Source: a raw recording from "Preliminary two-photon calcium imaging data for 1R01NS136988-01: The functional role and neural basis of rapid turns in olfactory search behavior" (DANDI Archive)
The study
In the fruit fly's central complex, GLNO neurons relay self-motion information through the paired noduli to the EPG compass neurons, which track heading. The authors image GLNO neurons in tethered flying flies during mechanical or visual stimulation simulating rotation at different speeds, to ask how mechanosensation contributes to estimating self-rotation during rapid flight turns (saccades).

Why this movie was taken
It is one of many sessions in the collection, here with visual yaw motion. The fly is a 3-day-old female Drosophila (sub-21; UAS-GCaMP7f; UAS-tdTomato x R76E11-Gal4). Left panel: GCaMP7f, brighter with calcium. Right panel: tdTomato, an activity-independent reference, same field. The file's channel labels appear swapped, so the preparers reassigned them. The two noduli lie one above the other; which is the fly's left is not stated, and the picture may be rotated or mirrored. The clip is an excerpt (raw frames 429-1370 of 3108), 0 to 59.67 s, 157 frames about 0.38 s apart, each averaging 6 raw frames, background-subtracted and smoothed. Contrast is fixed per panel. Motion and bleaching are uncorrected. Scale, stimulus times and wing movements are not given. Nobody chose it for an event.

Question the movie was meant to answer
Does calcium in the GLNO neurons of the two noduli change during a flight session with visual yaw motion, and if so, when and where?

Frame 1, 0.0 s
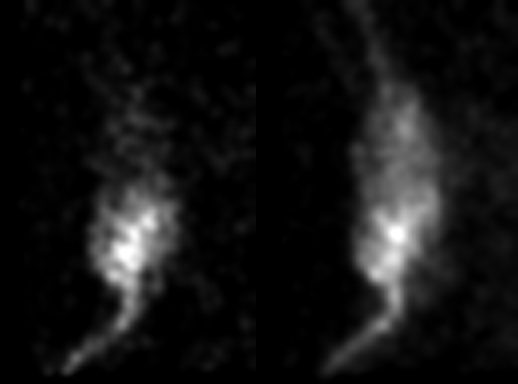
GLNO neurons gather input outside the noduli, in the gall and lateral accessory lobe, and send axons that branch through the paired noduli, midline neuropils of the central complex. In other work, they contact PEN neurons there, which shift the EPG heading signal as the fly turns. Because yaw has a direction, the two sides would be expected to change in opposite ways during rotation. This session tests whether visual yaw motion changes calcium in these terminals, and on which side.

At the start, GLNO calcium looks strongly lopsided. The lower nodulus is bright in GCaMP7f, most intensely in a patchy core that is probably clustered terminals, and so is the neurite bundle entering it. The upper nodulus is barely above background, yet tdTomato shows its arbor and its own neurite bundle clearly, so the neurons there are present but quiet. tdTomato is also stronger in the lower arbor, so more labelled membrane or better focus explains part of the difference, but apparently not all of it.

One frame gives no baseline: the lower side could be tonically active, already responding to a turn, or simply expressing more GCaMP7f. Whether the imbalance moves independently of tdTomato will separate these.

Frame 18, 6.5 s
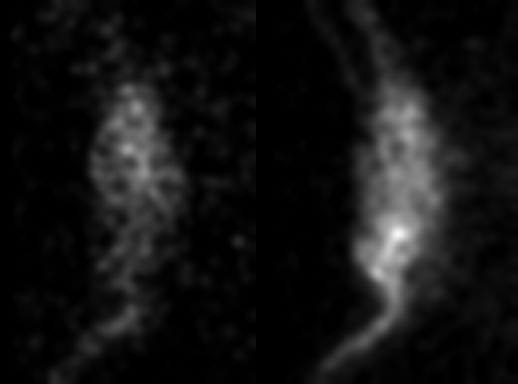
The GLNO neurons have swapped their left-right balance: calcium has fallen in the terminals of the lower nodulus and risen in those of the upper one. The lower side was not steadily active beforehand. Its GCaMP7f fell by about half by 1.5 s, stayed low for roughly a second, recovered to a bright core from 2.7 s, then fell again by 5.4 s. Only after this second fall does the upper arbor clearly light up, between 5.4 and 6.5 s, though less brightly than the lower core at its peak. The first dip brought no comparable upper rise, so the sides are not strict mirror images.

The tdTomato arbors keep nearly the same shape, with the lower still stronger and changes of only about a tenth to a fifth, so focus drift or a fixed expression difference cannot explain the reversal. Falls within about a second fit reduced spiking plus calcium clearance and sensor decay. A change in yaw direction, seen or attempted by the fly, could shift drive between sides, but without stimulus or wing records that remains a guess.

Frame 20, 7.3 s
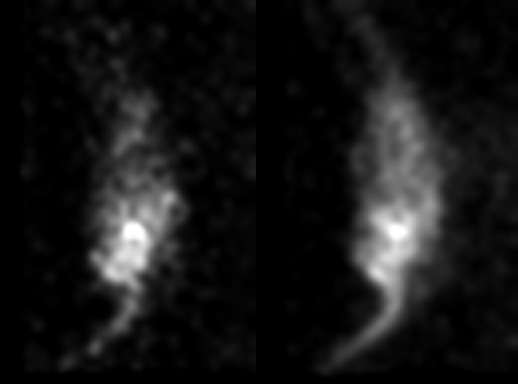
The GLNO neurons have swung back: calcium surges in the terminals of the lower nodulus and subsides in those of the upper one. The lower arbor starts to rise by 6.9 s, while the upper is still lit, so both sides are briefly active at a similar, modest level. By 7.3 s GCaMP7f is intense in the lower core and brighter in the neurite just outside it, while the upper arbor has dimmed without going fully dark.

A rise this fast probably reflects a burst of spikes opening calcium channels in the terminals. The upper fall is steep for GCaMP7f, and tdTomato also dims somewhat there as the tissue shifts, so movement may exaggerate that loss. It cannot explain the much larger lower surge.

The upper side's lead was therefore brief, no more than about a second. Such alternation would suit a signal for turn direction, with yaw perhaps reversing here, but no stimulus or wing record confirms that.

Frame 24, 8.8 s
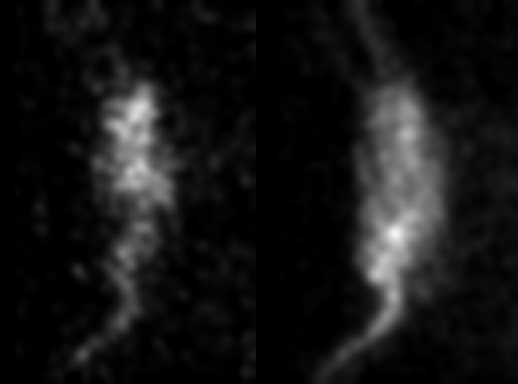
The GLNO neurons reverse balance a second time, with calcium leaving the lower nodulus's terminals as it rises in the upper ones. The lower burst is brief: its GCaMP7f core stays intense until 7.6 s, is fading by 8.0 s and falls steeply by 8.8 s, leaving weak signal in the arbor and its neurite. The upper arbor is nearly dark at 8.0 s while its tdTomato persists, so its earlier decline was real and not mainly movement. It then rises across the whole arbor, passing through a modest level on both sides at 8.4 s.

tdTomato dims slightly in the lower arbor at 8.8 s, far too little to account for the GCaMP7f loss.

Here the fall and rise overlap closely, unlike the first lower dip. Opposite-signed yaw input to each side could do this, as could inhibition between sides; these images cannot separate them. Two upper-led phases about 2 s apart suggest alternation, but do not establish a rhythm.

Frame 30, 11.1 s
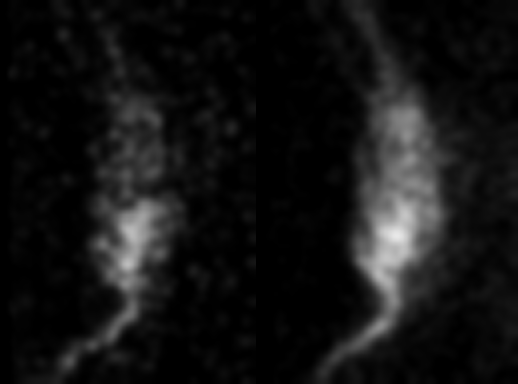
The GLNO neurons hand the lead back to the lower nodulus, this time through a pause at near balance rather than a direct flip. The upper terminals lose calcium unevenly, dimming at 9.2 s but still leading at 9.6 s. By 9.9 s GCaMP7f is about equal on the two sides, and both stay at a modest level through 10.7 s. Then, within one frame, calcium rises in the lower arbor's core and its incoming neurite while the upper arbor falls further. The lower rise is itself moderate, well short of the surge at 7.3 s.

The tdTomato arbors keep their general shape and brightness, apart from a slightly broader lower core at 11.1 s, so movement does not explain the switch. The neurite brightens within the same frame as the arbor, so the axon as well as its terminals probably takes part, but sampling this slow cannot show which leads.

Modest, matched activity could mean little net yaw drive, with the late split marking a renewed turn signal, but this is a guess. The longer gap makes a regular rhythm less likely.

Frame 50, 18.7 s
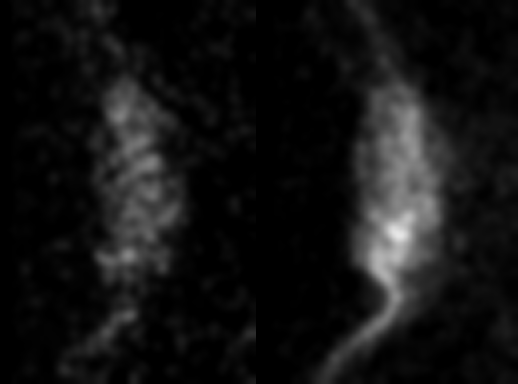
The GLNO neurons of the lower nodulus hold the lead through two calcium surges, then lose it to the upper side for about half a second. GCaMP7f in the lower core and its incoming neurite builds to an intense level from 12.6 to 13.8 s, while the upper terminals go almost dark. Both sides are weak at 14.9 s, the lower core surges again by 15.3 s and stays high to 16.8 s, and it fades by 17.6 s. Calcium then rises across the upper arbor, which leads about two to one at 18.0 and 18.4 s; by 18.7 s it has eased and the sides roughly match.

Lower tdTomato dips only about a tenth at the lull, far less than GCaMP7f. A slight shift at 18.7 s may affect the fine pattern, but not the loss of lower dominance.

The lull at 14.9 s is informative: lower activity collapsed without the upper side rising. Release from inhibition by the lower side therefore does not seem enough; the upper neurons probably need their own excitatory drive. The paired surges could reflect repeated turn signals in one direction, but this remains a guess.

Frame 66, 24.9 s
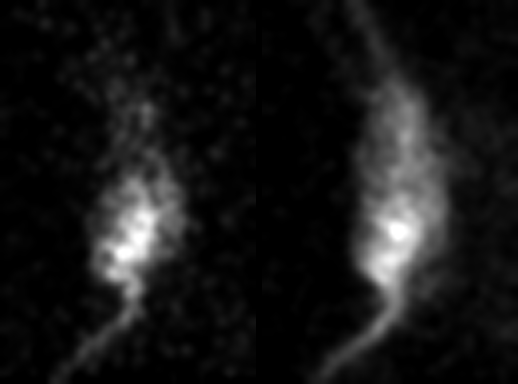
The GLNO neurons run through a full exchange: the lower nodulus surges, the upper one answers with a burst that matches its strongest so far, and the lower then retakes the lead. Calcium in the lower core and its neurite is high at 19.9 s, and both sides are modest by 21.8 s. At 23.0 s the upper terminals are bright, with an intense spot at the end far from the lower nodulus, while the lower arbor is nearly dark. Averaged over the arbor, this burst equals the one at 8.8 s; the spot is what stands out.

The upper spot rivals the lower core's GCaMP7f although tdTomato is weaker there and shows no matching spot. The upper neurons can therefore respond strongly, and their weaker peaks probably reflected weaker drive more than a fixed limit in sensor or focus.

The upper burst is already declining by 23.3 and 23.7 s, still in the lead, while the lower side stays quiet. The lower core surges only at 24.1 s and is intense by 24.5 s, its neurite brightening a frame later than its terminals. Lower activity therefore need not rise first for an upper burst to weaken. Each side probably follows its own changing input, perhaps opposite yaw directions.

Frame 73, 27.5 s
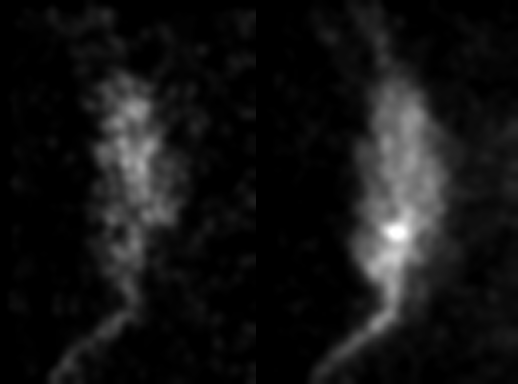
The GLNO neurons of the lower nodulus fire a second calcium surge, fall quiet, and then yield the lead to the upper side. GCaMP7f in the lower core drops to a moderate level by 25.6 s, rebounds strongly at 26.0 s to peak at 26.4 s while the upper terminals stay dim, and fades through 26.8 s. By 27.2 s both sides are weak. Only then, within one frame, does calcium rise through the upper arbor.

tdTomato varies by only about a tenth through the rebound and the decline to 27.2 s, so these follow activity. At 27.5 s the lower arbor shifts and its tdTomato dims slightly, which may exaggerate its last loss but does not explain the upper rise.

The doublet resembles the earlier paired surges, probably pulses of renewed drive rather than one sustained input. The lower neurite is brightest at 26.8 s, one frame after its terminals peak, and stays visible as they dim, so it is a delayed guide to terminal activity; slower calcium clearance in the axon could explain this.

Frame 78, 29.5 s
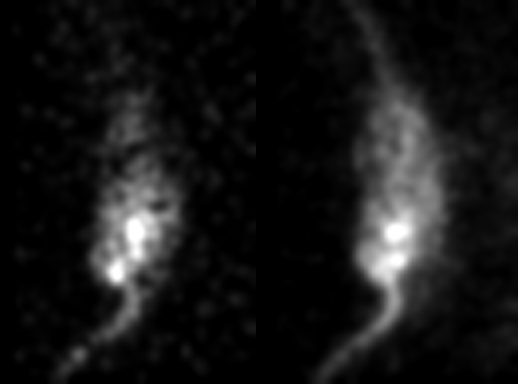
The GLNO neurons of the lower nodulus retake the lead abruptly after the upper side has held a modest, sustained one. The upper terminals stay active from 27.5 to 28.7 s without building to the strong burst seen at 23.0 s, and the lower arbor is weak throughout. By 29.1 s GCaMP7f surges in the lower core while the upper arbor is only partly dimmed; by 29.5 s the upper side is nearly dark.

The lower tdTomato gains a second bright spot as the tissue shifts slightly, which may alter the fine pattern. The intense GCaMP7f spot at the arbor's edge has no matching tdTomato spot, and the overall surge is far larger than the reference change, so calcium rose.

The lower neurite brightens less than the terminals and is clearest only at 29.5 s. Terminals probably admit more calcium per spike, so its brightness cannot show how activity travels. The upper plateau perhaps reflects weak, steady drive, replaced by stronger drive to the lower side.

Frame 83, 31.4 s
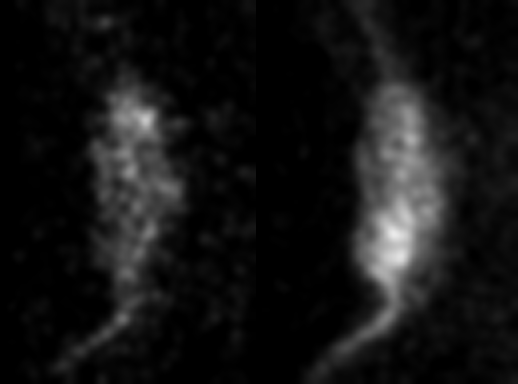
The GLNO neurons of the lower nodulus hold their calcium high for about 1.5 s, then hand the lead to the upper side in a closely overlapping exchange. GCaMP7f stays bright in the lower core from 29.1 through 30.6 s, with some flicker, while the upper terminals remain near dark. By 31.0 s the lower core has dimmed steeply and weak signal appears across the upper arbor; by 31.4 s the upper side leads modestly.

The tdTomato core is still bright at 31.0 s, so the lower fall is real, though a tissue shift at 31.4 s may blur its remaining pattern.

GCaMP7f would probably decay noticeably over that time, so the plateau suggests continued spiking, perhaps during a longer turn signal in one direction. The upper rise is strongest at the end far from the lower nodulus, as at 23.0 s, hinting that terminals there respond more strongly or lie in better focus.

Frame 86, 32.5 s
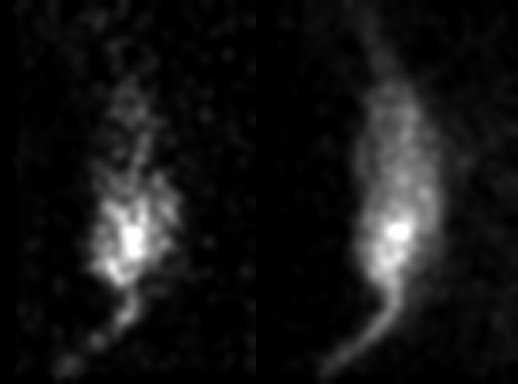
The GLNO neurons return the lead to the lower nodulus after an upper-led phase of well under a second. Calcium remains higher in the upper terminals at 31.7 s, while the lower arbor and its neurite are faint. By 32.1 s GCaMP7f is modest and nearly even across both arbors. Only then, within one frame, does it surge in the lower core as the upper terminals fall to weak signal.

The lower core's tdTomato concentrates into a bright spot by 32.1 s, before the GCaMP7f surge, and changes little by 32.5 s. A tissue shift may therefore shape the pattern, but cannot explain the surge. Slight tdTomato dimming in the upper arbor may exaggerate its loss.

As at 6.9 to 7.3 s, both sides share activity before the lower one takes over. Residual sensor signal from the fading upper side, overlapping new lower spiking, could produce this, so it need not mean that both fire together. A brief reversal in yaw drive would fit, but remains a guess.

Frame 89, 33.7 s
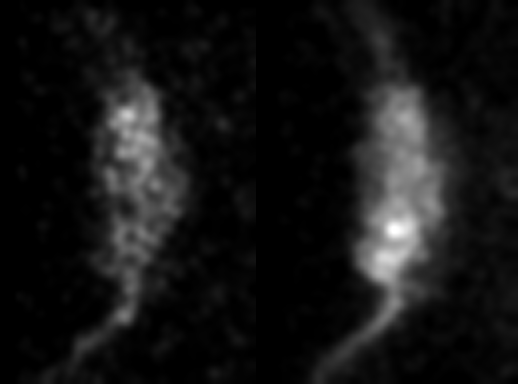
The GLNO neurons of the lower nodulus end a burst lasting about a second, and the upper side takes the lead again. GCaMP7f in the lower core is still bright at 32.9 s, though over a smaller area, and drops steeply by 33.3 s, when the upper terminals have begun to brighten. By 33.7 s calcium has risen through the upper arbor while the lower one has faded further.

The lower core keeps its bright tdTomato spot throughout, so its terminals stayed in view and the calcium loss is real. The upper arbor's tdTomato brightens slightly at 33.7 s, too little to explain the whole rise. Its far end again shows the strongest GCaMP7f, but a faint tdTomato brightening there leaves focus or labelling as a partial cause.

The lower fall and upper rise overlap: by 33.3 s the lower side has lost more than half of what it loses by 33.7 s, and the upper has made about a third of its gain. Because calcium and sensor signal decay slowly, lower spiking probably dropped just before upper drive arrived. A yaw reversal would fit, but is a guess.

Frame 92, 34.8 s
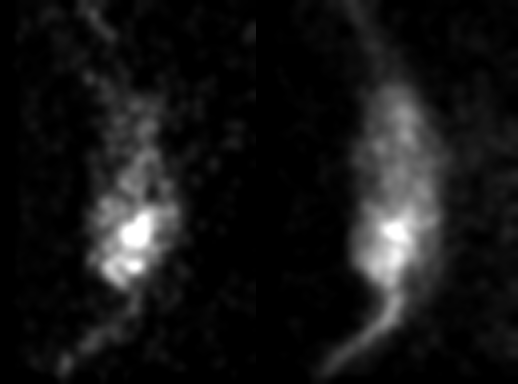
The GLNO neurons swing back to the lower nodulus after the upper side has led for about a second. Calcium is still concentrated in the upper terminals at 34.0 s, when the lower arbor is at its dimmest. By 34.4 s the lower terminals have partly recovered and the two sides are close to even. Within one more frame GCaMP7f surges in the lower core and the upper arbor falls to weak signal.

The most intense signal sits on the bright tdTomato spot, so densely packed labelled membrane probably sets where the surge looks strongest. That spot was already present at 33.7 s with little GCaMP7f, so its timing reflects calcium. Slight tdTomato dimming in the upper arbor may exaggerate its fall.

The lower neurite stays faint during the surge, supporting the view that calcium entry is concentrated in the terminals. Another yaw reversal could drive this, but that remains a guess.

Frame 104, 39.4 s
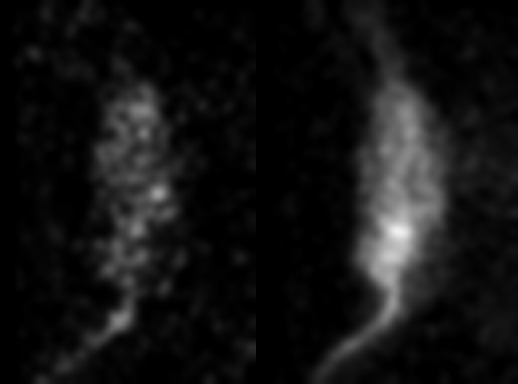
The GLNO neurons of the lower nodulus stay active for nearly 4 s, far longer than the plateau of about 1.5 s around 30 s, before dropping to near balance with the upper side. GCaMP7f in the lower terminals stays high through 38.6 s with some flicker, easing by 36.3 s, recovering at 36.7 s, dipping briefly at 37.5 s and recovering again, while the upper terminals become almost dark. Between 38.6 and 39.4 s the lower signal collapses and weak calcium returns across the upper arbor.

tdTomato's bright spot softens at 37.1 and 39.4 s, so tissue movement alters the fine pattern, but the lower arbor stays in view and its loss of calcium is real.

The lower neurite, faint at 34.8 s, brightens by 36.3 s and outlasts the terminal signal at 39.4 s. Calcium there probably accumulates during sustained spiking and clears more slowly, which fits its weak response to brief bursts. Because the terminals keep returning to near their early level, the drive was probably sustained or renewed with little adaptation, perhaps by a prolonged yaw in one direction.

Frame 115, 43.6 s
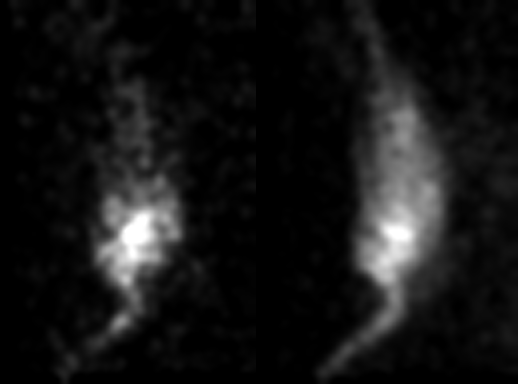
The GLNO neurons exchange the lead twice before returning to strong lower activity. The upper terminals light up at 39.8 s, more than twice as bright as the lower ones, and are fading by 40.2 s. At 40.5 s the lower core surges, with two intense spots, but this burst is short: it is dimmer by 40.9 s and gone by 41.3 s, when calcium again fills the upper arbor. The upper signal builds to 42.5 s, clearest toward its far end at 42.1 s, until it is about three times as bright as the lower. By 42.8 s the lower arbor has brightened broadly while the upper side remains partly active, and by 43.6 s its core is intense and the upper terminals are weak.

tdTomato concentrates somewhat in the lower core at 43.6 s and dims at the upper arbor's far end, so movement may exaggerate the contrast, but the GCaMP7f surge is far larger.

The aborted lower burst and the upper response that outlasts it show that either side's activity can be brief or sustained, so burst length is probably set by the input rather than being fixed. Yaw drive that reversed repeatedly over these 4 s could produce this, but remains a guess.

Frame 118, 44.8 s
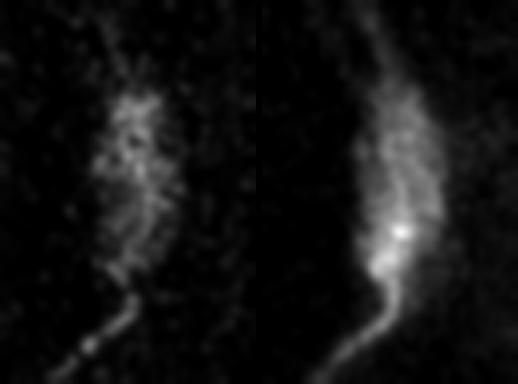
The GLNO neurons of the lower nodulus end their burst after little more than a second, and the upper side takes a modest lead. GCaMP7f in the lower core has already dropped from its peak at 44.0 s, and by 44.4 s both arbors are weak, with the lower still slightly ahead. By 44.8 s calcium has risen through the upper terminals, again most clearly toward their far end, and the upper neurite is faintly visible. The lower fall thus starts before the upper rise, as at 33.3 s, probably as lower spiking stops and drive to the other side builds.

The lower tdTomato spot stays bright, so the calcium loss is real.

The lower neurite remains clear at 44.8 s, outshining its own terminals. My suggestion that it accumulates calcium mainly during sustained spiking now looks too narrow, because this burst was brief; slow clearance may suffice, although slightly sharper tdTomato there suggests better focus also contributes.

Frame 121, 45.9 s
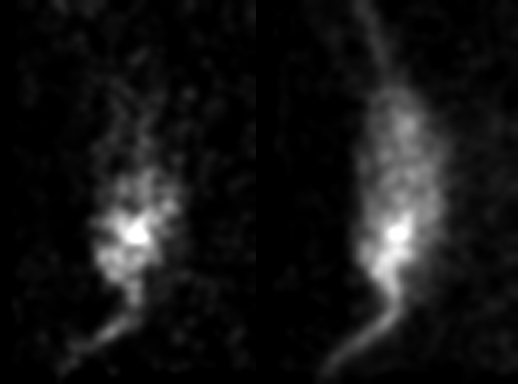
The GLNO neurons return the lead to the lower nodulus after about a second of modest upper activity. Calcium still favours the upper terminals at 45.1 s, when the lower arbor is at its dimmest. By 45.5 s the lower terminals have risen to near balance while the upper ones stay active, and one frame later GCaMP7f is intense in the lower core and the upper arbor is almost dark.

The lower tdTomato spot enlarges by 45.9 s, so focus may sharpen the peak, but it was already bright at 45.5 s with only modest GCaMP7f.

Upper-to-lower handovers have often passed through shared activity like this, whereas several lower-to-upper ones passed through a shared lull. Stronger lower drive, or better detection of it, could explain that asymmetry.

The lower neurite fades through 45.5 s, even as its terminals recover, while its tdTomato persists. This supports slow calcium clearance after the previous burst. It is only partly brighter at 45.9 s.

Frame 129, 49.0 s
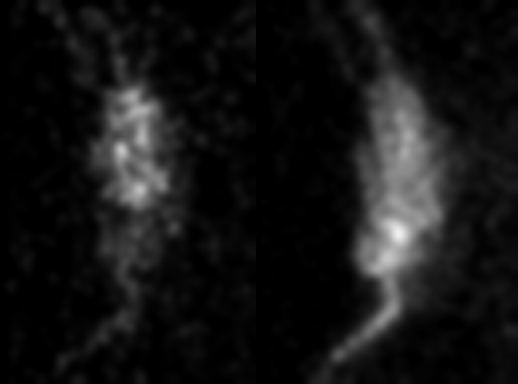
The GLNO neurons move from a lower burst, through more than a second of shifting near-balance, to a strong upper response. GCaMP7f stays intense in the lower core at 46.3 s, then halves within one frame as calcium rises across the upper arbor, which leads slightly at 46.7 s. That rise does not build: the sides are close at 47.0 and 47.4 s, and the lower core leads moderately at 47.8 and 48.2 s. The upper terminals brighten again at 48.6 s, and by 49.0 s calcium is high through their whole arbor, similar to their other strong bursts, while the lower one is weak.

tdTomato softens in the lower arbor and shifts slightly at 49.0 s, but the upper gain far exceeds any reference change.

The signal reaches the border with the lower nodulus and stops sharply there, marking where one side's terminals end. The far end is still somewhat brighter than the near end, as in most earlier upper bursts. Weak net yaw drive that wavered before a turn signal favouring the upper side would fit, but is a guess.

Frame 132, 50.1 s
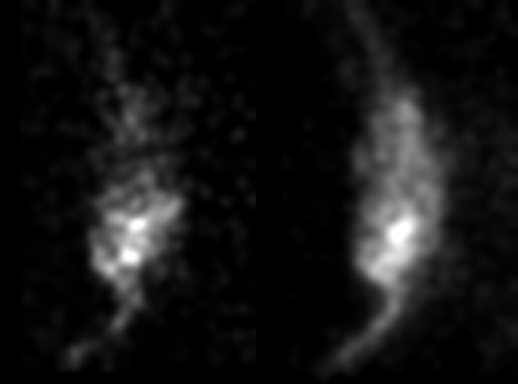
The GLNO neurons return the lead to the lower nodulus after the strong upper burst proves brief. Calcium in the upper terminals is already declining at 49.3 s, while the lower arbor is still weak. By 49.7 s both are modest, with the upper still somewhat ahead. One frame later GCaMP7f is intense in the lower core, and the upper arbor has dropped to weak signal.

Because the upper decline starts before any clear lower rise, lower activity probably does not trigger it. Upper drive probably weakens first, and its residual calcium then overlaps new lower spiking, giving the shared phase seen in earlier handovers.

A small spot near where the neurite enters the lower arbor brightens at 49.7 s and becomes one of two peaks at 50.1 s. tdTomato's bright spot matches only the other peak, so labelling density alone does not set where calcium is highest. That tdTomato spot enlarges at 50.1 s as the upper arbor dims slightly, so movement may exaggerate the contrast. A yaw reversal would fit, but is a guess.

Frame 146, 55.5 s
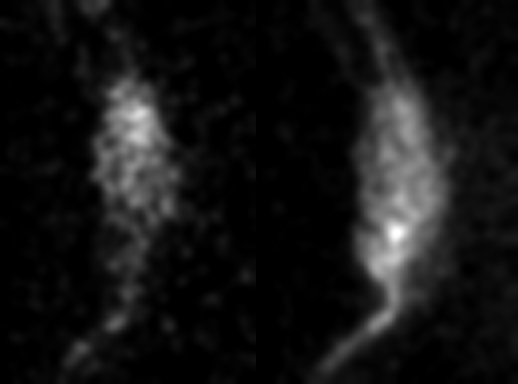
The GLNO neurons of the lower nodulus sustain their activity for about 2 s, dip, surge once more, and finally yield to a strong upper response. GCaMP7f is intense in the lower core through 52.0 s, when its neurite is also clear. It dims at 52.4 s, and at 52.8 s the upper terminals rise modestly while the lower ones still lead. This upper rise lasts one frame: at 53.2 s the lower core surges back to near its earlier level and the upper arbor is weak again. The lower side then fades through 53.9 s and both are fairly weak at 54.3 s. After a small lower flicker at 54.7 s, calcium rises through the upper arbor at 55.1 s and fills it by 55.5 s as the lower falls further.

The upper rise at 52.8 s shows that partial lower activity does not prevent an upper response, arguing against a strict winner-take-all switch, although residual sensor signal could inflate the overlap. Brief upper drive during a momentary drop in lower drive would fit, perhaps a small yaw correction.

tdTomato's lower spot shrinks at 55.5 s, but the arbor and neurite stay clear, so the calcium loss is real.

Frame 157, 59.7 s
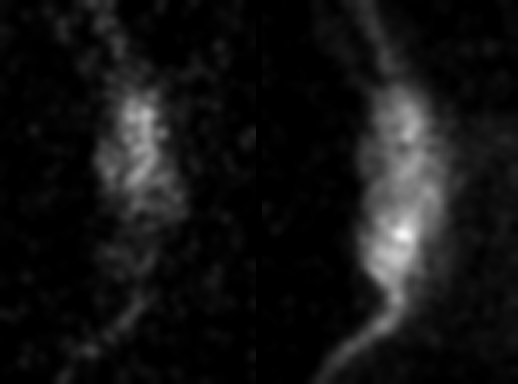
The GLNO neurons of the upper nodulus keep calcium raised for the last 4 s, their longest active phase in this clip, with one approach to balance. The upper terminals still lead at 56.2 s and are as bright at 56.6 s as in their strongest earlier bursts. By 57.4 s they have eased while GCaMP7f has risen modestly through the lower arbor, and at 57.8 s the sides are nearly even. The lower rise does not build into a surge: by 58.1 s the upper side leads again by more than two to one, and it holds a strong, fluctuating signal to 59.3 s, dropping somewhat in the last frame, as the lower terminals become faint.

The lower tdTomato stays bright, so the low calcium there is real; slight movement may explain the narrower upper pattern at 59.7 s.

Upper activity can therefore persist, not only pulse, probably through continued spiking. Sustained yaw drive with a brief weakening or reversal would fit. Over the clip, calcium shifts repeatedly between noduli, mostly in opposition, but without stimulus times or wing records its link to visual yaw remains untested.

